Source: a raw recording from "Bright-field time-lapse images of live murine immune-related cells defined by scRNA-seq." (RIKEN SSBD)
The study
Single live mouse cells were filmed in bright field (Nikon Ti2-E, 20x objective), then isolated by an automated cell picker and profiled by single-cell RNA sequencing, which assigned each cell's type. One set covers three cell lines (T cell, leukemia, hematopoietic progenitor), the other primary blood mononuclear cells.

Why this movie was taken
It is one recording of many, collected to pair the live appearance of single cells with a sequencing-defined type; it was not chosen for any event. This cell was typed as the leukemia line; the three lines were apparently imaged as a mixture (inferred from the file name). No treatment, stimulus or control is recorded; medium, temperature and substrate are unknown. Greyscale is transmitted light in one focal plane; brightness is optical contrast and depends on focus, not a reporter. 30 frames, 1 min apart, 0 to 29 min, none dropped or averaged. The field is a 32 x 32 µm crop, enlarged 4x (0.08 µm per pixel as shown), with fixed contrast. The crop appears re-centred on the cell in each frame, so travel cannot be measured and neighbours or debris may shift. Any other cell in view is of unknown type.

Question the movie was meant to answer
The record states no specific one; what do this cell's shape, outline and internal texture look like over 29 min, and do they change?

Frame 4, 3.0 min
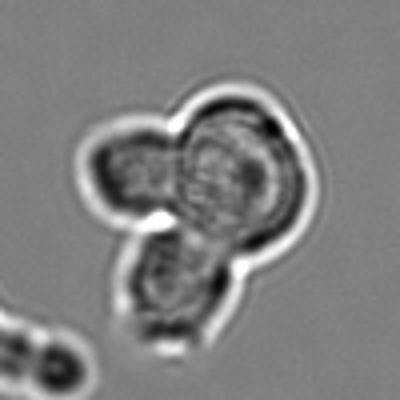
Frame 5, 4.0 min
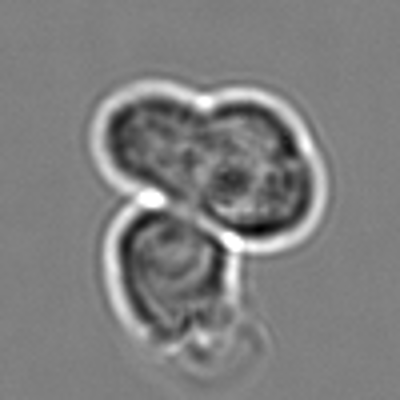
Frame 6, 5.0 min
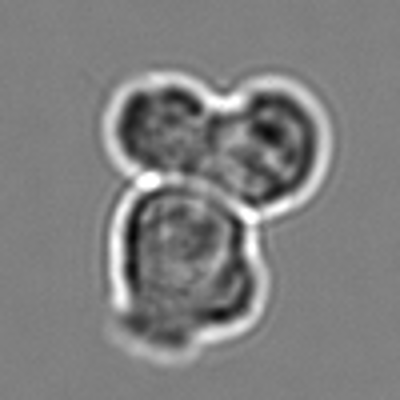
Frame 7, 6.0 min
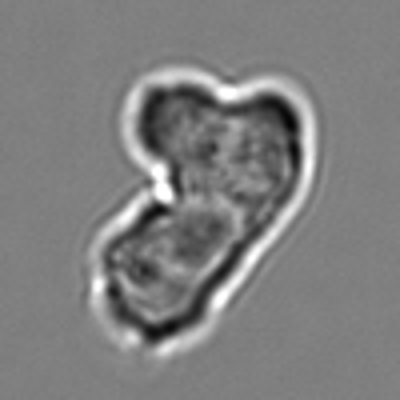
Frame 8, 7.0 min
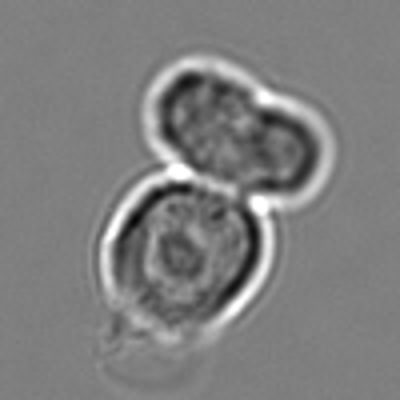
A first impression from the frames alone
The body appears to pass through a waist of roughly constant width, which may become the neck of the small body. Seen in frames: a waist forms at 3 min. The upper compartments then shrink while the lower one grows, and the waist stays about 7-8 µm wide instead of closing. By 8-9 min only a 6-7 µm body remains on the far side. Established knowledge: classical descriptions of migrating lymphocytes include a constriction ring that the body passes through, ending near the tail. Inference: this cell may do the same without visible confinement, so one structure would be first a waist and then the boundary of a uropod-like rear. That would link the early waist, the transfer of area and the later small body as one process. Tilt, overlap or two cells sliding could mimic part of it.

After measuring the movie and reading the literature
Leukemia cell empties forward past its own waist
In one filmed mouse leukemia cell, most of the outline area shifted in about seven minutes from the rear side to the front side of a waist 8-9 micrometres wide, which then tightened and probably became the neck of a small rear knob; what makes the waist was not tested.

The tests that would settle the cause (3D membrane imaging, actin or myosin labels, inhibition, faster sampling) cannot be run on this record. What follows concerns one event in one of six movies, one of four leukemia cells.

Seen: from 3 min the cell has a waist, and projected area moves across it. Between 3 and 10 min the leading compartment grows from 56 to 162 um2 and the rear one shrinks from 161 to 34 um2. At 5-7 min the sides are near equal and were assigned by eye. Total area varies between 234 and 180 um2, so rounding, tilt and overlap in a single focal plane contribute and could exaggerate the transfer.

"Constant width" holds only in part. At the halo edge the waist is 8.1-9.0 um from 3 to 7 min, then narrows to 5.4 um at 12 min. Notch-peak distances already fall from 8.2 to 6.8 um between 5 and 7 min, and at 6 min there is a notch on one side only.

The crops follow the cell, but their faint background can be registered: correlation 0.52-0.65 against nulls near 0.3, with links agreeing to 0.07 um. This gives a test of the ring idea, and it went against the simplest form. From 3 to 7 min the waist is carried about 21 um with the cell. From 7 to 10 min it moves only 2.6 um while the front advances 9.3 um; then it jumps forward. A brief hold is supported by four frames; a ring fixed throughout is not. If the background belongs to the optics, stage error adds to these positions.

The waist moved 1.6 um along the axis between 7 and 8 min, while the rear fell from about 100 to 46 um2, so early waist and later neck are probably one structure. Trailing fibres beyond the knob fit a tethered rear.

Against this, a side lobe with a 6.5-7.6 um neck existed from the start, so the knob may be an old rear. Bright bands span the waist at 4, 5 and 7 min, as between two closed bodies, and the cell is larger than three other leukemia cells. The open interior at 6 min makes two cells less likely but does not exclude them.

No other movie shows the full sequence; one leukemia cell has a short-lived waist. The nearest paper opened, PMC9763939, shows uropods in confined leukemic B cells. What is left is this measured sequence in a single cell. Constriction-ring passage is recalled from classical work that I could not retrieve. A ring, actomyosin, and uropod identity remain untested.

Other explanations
1) Persistent rear lobe (about 22%): the side lobe present at 0-3 min (neck 6.5-7.6 um) is the later knob, and the waist at 3-7 min is a separate transient fold. For: similar neck width; two-lobed upper part at 4-7 min. Against: the neck at 8 min lies 1.6 um along the axis from the waist at 7 min. The lobes cannot be followed individually at 1-min sampling, so this is not excluded.
2) Two cells, or a cell with an attached body, sliding over each other (about 12%). For: bright bands at the waist at 4, 5 and 7 min (axial peaks 159, 159, 187; background 127); median total area 195 um2 against 103-146 um2 in three other leukemia cells, while the main body alone at 8-10 min is 141-162 um2. Against: at 6 min no closed band (axial peak 146, broad); the upper part loses about 127 um2 as the lower gains about 106 um2 (3-10 min).
3) Tilt, focus or out-of-plane folding (about 6% as sole cause; a likely contributor). For: total area changes between 234 and 180 um2, and at 13 min the knob overlaps the body. Against: progressive reciprocal change over 7 min.
4) Cytokinesis: not favoured; one side empties and two similar daughters are not formed.

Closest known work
Nearest opened: PMC9763939 (passages read): human B-cell leukemia/lymphoma lines under agarose polarize with pronounced uropods and migrate. Same: leukemic cell with a uropod-like rear. Differs: confined, human; the passages read do not describe body transfer across a waist. Left as new relative to it: the measured sequence in one cell, without recorded confinement, of waist, area transfer, brief hold and tightening into a neck.
PMC9869768 (opened, passages): review; uropod and myosin-driven rear retraction; no ring in passages read. PMC10557721 (opened, passages): septins and T-cell migration mode; no constriction-ring passage found. PMC3995717 (opened by keyword) and PMC7349263 (opened by keyword): leukemia cell motility; searched words not matched, so not read further. PMC11068741 and PMC4328143 (not opened, abstracts only): bleb-based amoeboid migration in other cells. The classical lymphocyte constriction ring (Lewis, 1931) is from memory; a check did not return it. It is a lead, not a test, and is why I do not claim a new kind.

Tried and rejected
Rejected: constant width over the whole 3-9 min; a ring fixed relative to the background throughout. Failed or unused: chord search at frames 2-3 (outline fused with a neighbour) and mid-body chords at frames 14-16, 23 and 27; first mask including the halo. Not done: numeric tracking of the nucleus or nucleolus through the waist, waist position in plate13_81 (about two frames only), volume estimates. The low minimum solidity of the main movie (0.61) is not used, as frames 2-3 are fused outlines.

